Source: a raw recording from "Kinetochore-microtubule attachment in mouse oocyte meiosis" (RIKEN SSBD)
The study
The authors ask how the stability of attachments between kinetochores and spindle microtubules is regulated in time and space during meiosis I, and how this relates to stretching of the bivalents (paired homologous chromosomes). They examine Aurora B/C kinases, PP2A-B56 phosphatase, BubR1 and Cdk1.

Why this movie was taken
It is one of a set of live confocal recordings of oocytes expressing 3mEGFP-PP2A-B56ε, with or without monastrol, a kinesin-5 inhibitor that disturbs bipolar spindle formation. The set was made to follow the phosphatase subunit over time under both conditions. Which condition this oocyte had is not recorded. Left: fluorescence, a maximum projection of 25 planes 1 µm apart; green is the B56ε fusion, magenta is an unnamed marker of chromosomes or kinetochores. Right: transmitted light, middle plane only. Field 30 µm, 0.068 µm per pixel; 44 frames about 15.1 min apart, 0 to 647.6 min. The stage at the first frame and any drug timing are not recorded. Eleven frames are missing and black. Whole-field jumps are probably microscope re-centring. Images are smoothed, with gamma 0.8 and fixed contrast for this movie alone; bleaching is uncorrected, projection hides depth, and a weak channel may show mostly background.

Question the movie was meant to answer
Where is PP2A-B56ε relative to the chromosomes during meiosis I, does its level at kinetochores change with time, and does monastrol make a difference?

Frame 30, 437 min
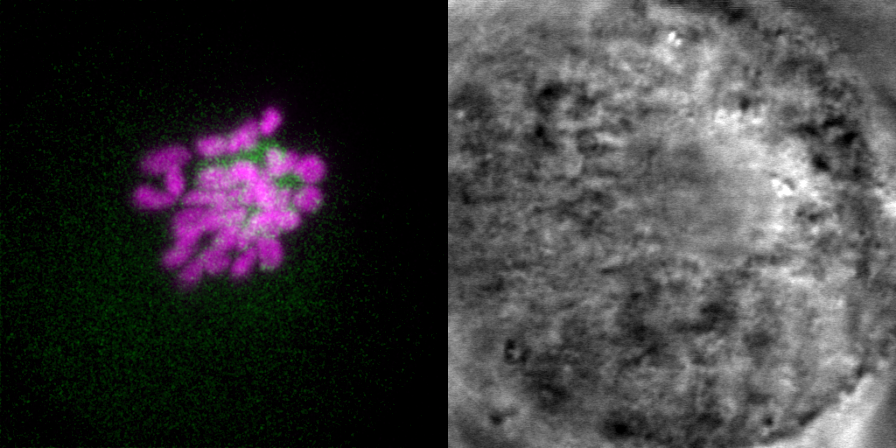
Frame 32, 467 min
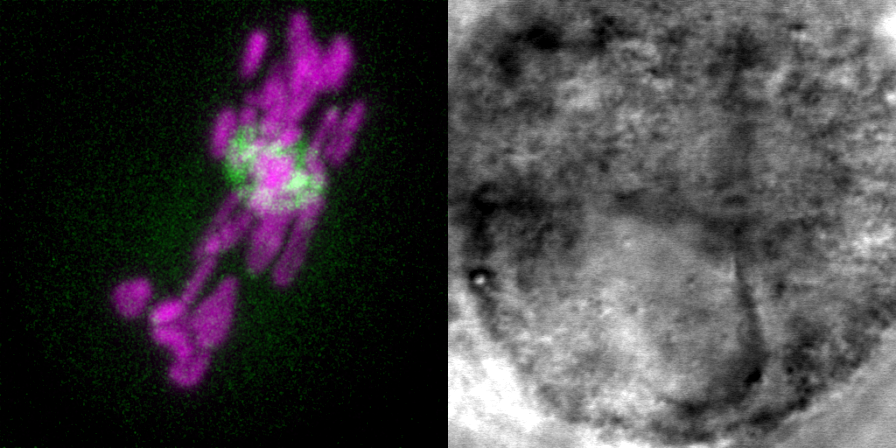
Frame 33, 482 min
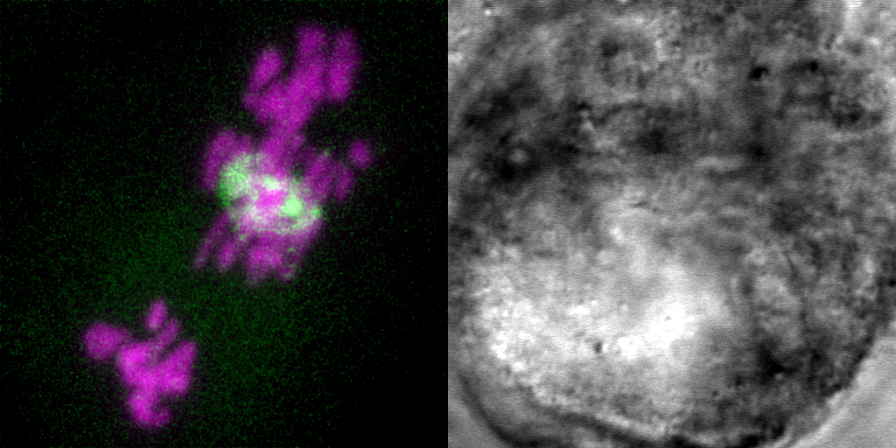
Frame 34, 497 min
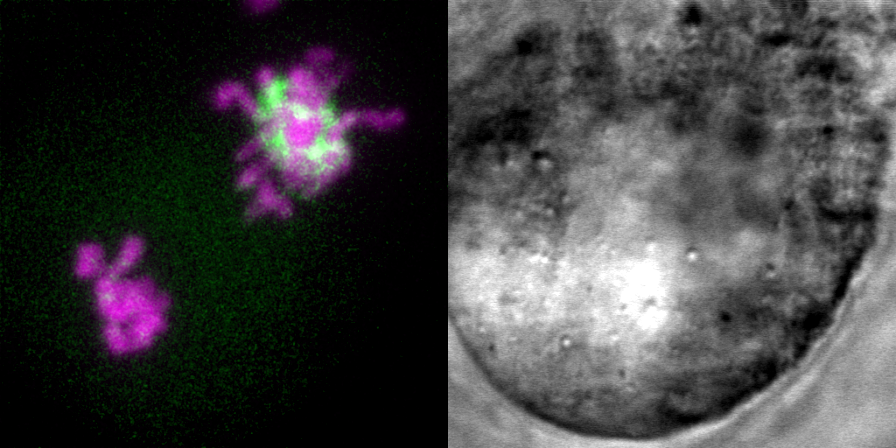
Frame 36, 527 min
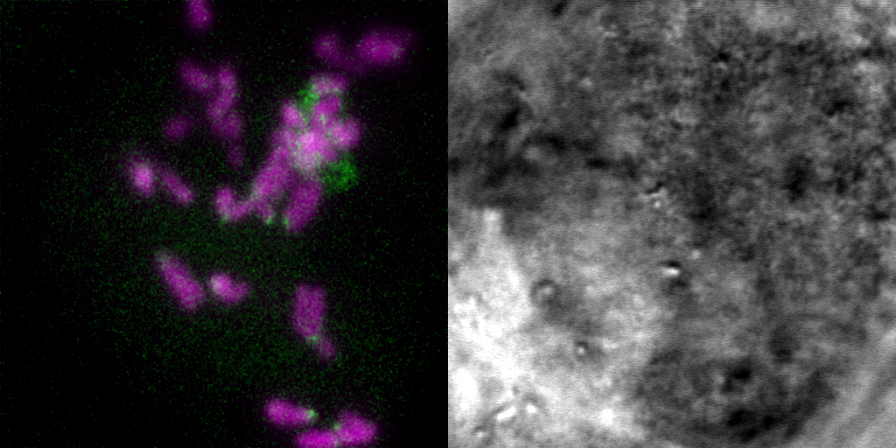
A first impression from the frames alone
PP2A-B56ε keeps the same rounded outline, about 7 µm across, whether the anaphase spindle is seen end-on or side-on, so it may be a shell or barrel rather than a flat midzone disc. Seen: at 437 min, when the chromosomes form a compact cluster, B56ε fills a rounded patch about 7 µm wide. At 467-497 min, when the sets stretch 26-30 µm across the field and the spindle axis must lie largely in plane, B56ε is still a rounded, patchy ring of about the same width, with chromatin inside it. Established: a midzone disc or furrow ring seen from the side should look like a bar across the axis. Inference: the phosphatase may line a roughly spherical or barrel-shaped structure around the stranded chromatin. Candidates are overlapping central-spindle bundles, a membrane or ER wrap, or a coat on unsegregated chromosomes. The notes call it a midzone but do not address this geometry. Another dividing oocyte of the set showed no comparable ring, so it may depend on the stranded chromatin or on expression level.

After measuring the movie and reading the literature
Phosphatase patch is flattened, not a round shell
In one of two mouse egg cells seen to divide, a phosphatase gathered between the separating chromosomes in a patch that was nearly round at first and then flattened along the direction of division, which rules out a round shell but does not settle whether it is a disc, a ring or a short barrel.

Three limits come first. There is no z-stack and no midzone marker, so the patch's identity and tilt are untested. L5, the one other oocyte with a clear anaphase, lacks it. And an evenly filled disc, the simplest idea, does not fit all frames.

As this oocyte (L8) enters anaphase I, B56ε dims at kinetochores and gathers in one patch among the chromosomes (frames 29-30). The patch is present in 6 of 6 available frames from 437 to 527 min, and is not explained by bleed-through or saturation.

The first reader saw an unchanged round outline. Only the long axis is unchanged, 7.1-7.8 µm. The short axis falls from 7.0 µm to 4.5-5.1 µm, and the ratio from 0.89 to 0.60-0.71 in 5 of 5 later frames, without overlap. Moments give a milder change in the same direction, to 0.69-0.79. In 3 of 3 frames with a readable chromatin axis, the flattening lies along it. Simulated spheres and round shells never flatten, so the round-shell reading is out.

What remains is less certain than the outline suggests. The patch is evenly filled at 437 min but dark in the middle in frames 32, 34 and 35 (core/rim 0.53-0.68), where simulated filled discs, even with chromosomes cut out, give 0.94 or more. Tilted rings and flattened hollow shells match those frames better, but fail the filled frame 30. The reader's barrel therefore survives. A midzone band that is filled early and later opens, or is parted by more chromatin than I modelled, is my best reading at about 70%.

Could the data handling produce it? Maximum projection hides depth and makes a tilted band look oval, which is probably why it looked round; it tends to fill holes, not make them. Smoothing is small against 5 µm. Real flattening over the 30 minutes between frames 30 and 32 cannot be told from a changed view.

In L5, 0 of 4 anaphase frames show a patch. The same detector finds the L8 patch pasted in at kinetochore-scaled brightness, and at half of it, though not reliably at a quarter. So the claim is for one oocyte, 1 of 2, and cannot be called general. Expression or monastrol might matter; neither is recorded.

The nearest paper opened shows B56 on the central spindle of worm oocytes; mouse oocyte midzone proteins form discs and rings. The source paper was not openly readable. What is left as new is a single mouse B56ε example with an unusual shape. The z-stack at 437-512 min would decide.

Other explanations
1. Open short barrel or ring as a lasting shape, possibly still midzone: about 13%. A ring 1.5-3 µm thick at 55-75° gives ratios of about 0.6-0.8 with core/rim from 0.2 to 1.07, which covers frames 32-35; a 5-µm barrel side-on gives 0.69-0.72. Against: filled, nearly round frame 30.
2. Flattened hollow shell (membrane, ER or coat flattened along the spindle): about 10%. A 4-µm one gives ratio 0.57-0.70 and core/rim 0.55-0.76, the closest simple match to frames 32, 34 and 35. Against: frame 30 (0.99 against 0.42-0.59) and frame 36 (1.22).
3. Round sphere or spherical shell, the first reader's main form: about 2%. Predicts 0.97-1.00; measured 0.60-0.71 in 5 of 5 later frames.
4. Coat on unsegregated chromatin: about 4%. Green does not follow magenta inside the outline in 5 of 6 frames and the arms outside carry little; frame 36 has +0.27, in a mask that includes other spots.
5. Bleed-through, saturation or scaling: about 1%.
Overexpression as the cause of midzone binding is compatible with any of these; untested.

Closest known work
Nearest: PMC7787666 (opened in passages): C. elegans oocyte meiosis I, B56 subunits PPTR-1 and PPTR-2 on the central spindle in anaphase. Same: B56 between segregating chromosomes in oocyte anaphase I. Differs: worm, other isoforms, no shape analysis. Left as new: the mouse B56ε example and its flattened, later hollow outline, in one oocyte.
PMC10654508 (opened in passages): mouse oocytes; PRC1, MKLP1 and MKLP2 at the midzone in anaphase I, PRC1 as two discs and MKLP1 as ring plus cap in telophase I. Differs: not PP2A-B56.
PMC5586252 (opened in passages): B' (B56) subunits including ε bind phosphorylated Cyk4/RACGAP1, a midbody component. Differs: not oocytes.
PMC12357305 (opened in passages): review; suggests KIF4A redirects PP2A-B56 to the central spindle in anaphase.
PMC7108865 (opened in passages): KIF4A-PP2A-B56 regulates the anaphase central spindle, citing Bastos 2014 (not opened).
PMC7072534 (opened in passages): review of PP2A-B56 in mouse oocyte meiosis I; a search for midzone, central spindle and midbody returned no passage on B56 there.
PMC7341875 (opened in passages): control spindle 33.6 µm, elongating about 7 µm; used for scale.

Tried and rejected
Automatic ellipse fit to a ring model: unstable, not used for axes. Loop segmentation in frames 41-42: broken up by noise. Chromatin axis in frames 30, 35, 36: not a reliable spindle axis. Exact tilt: not recoverable from a projection. My first reading, an evenly filled tilted disc at 80%: lowered after the core/rim test went against it. My first note of a diffuse glow in L5 as possible midzone: not above the field's own variation.

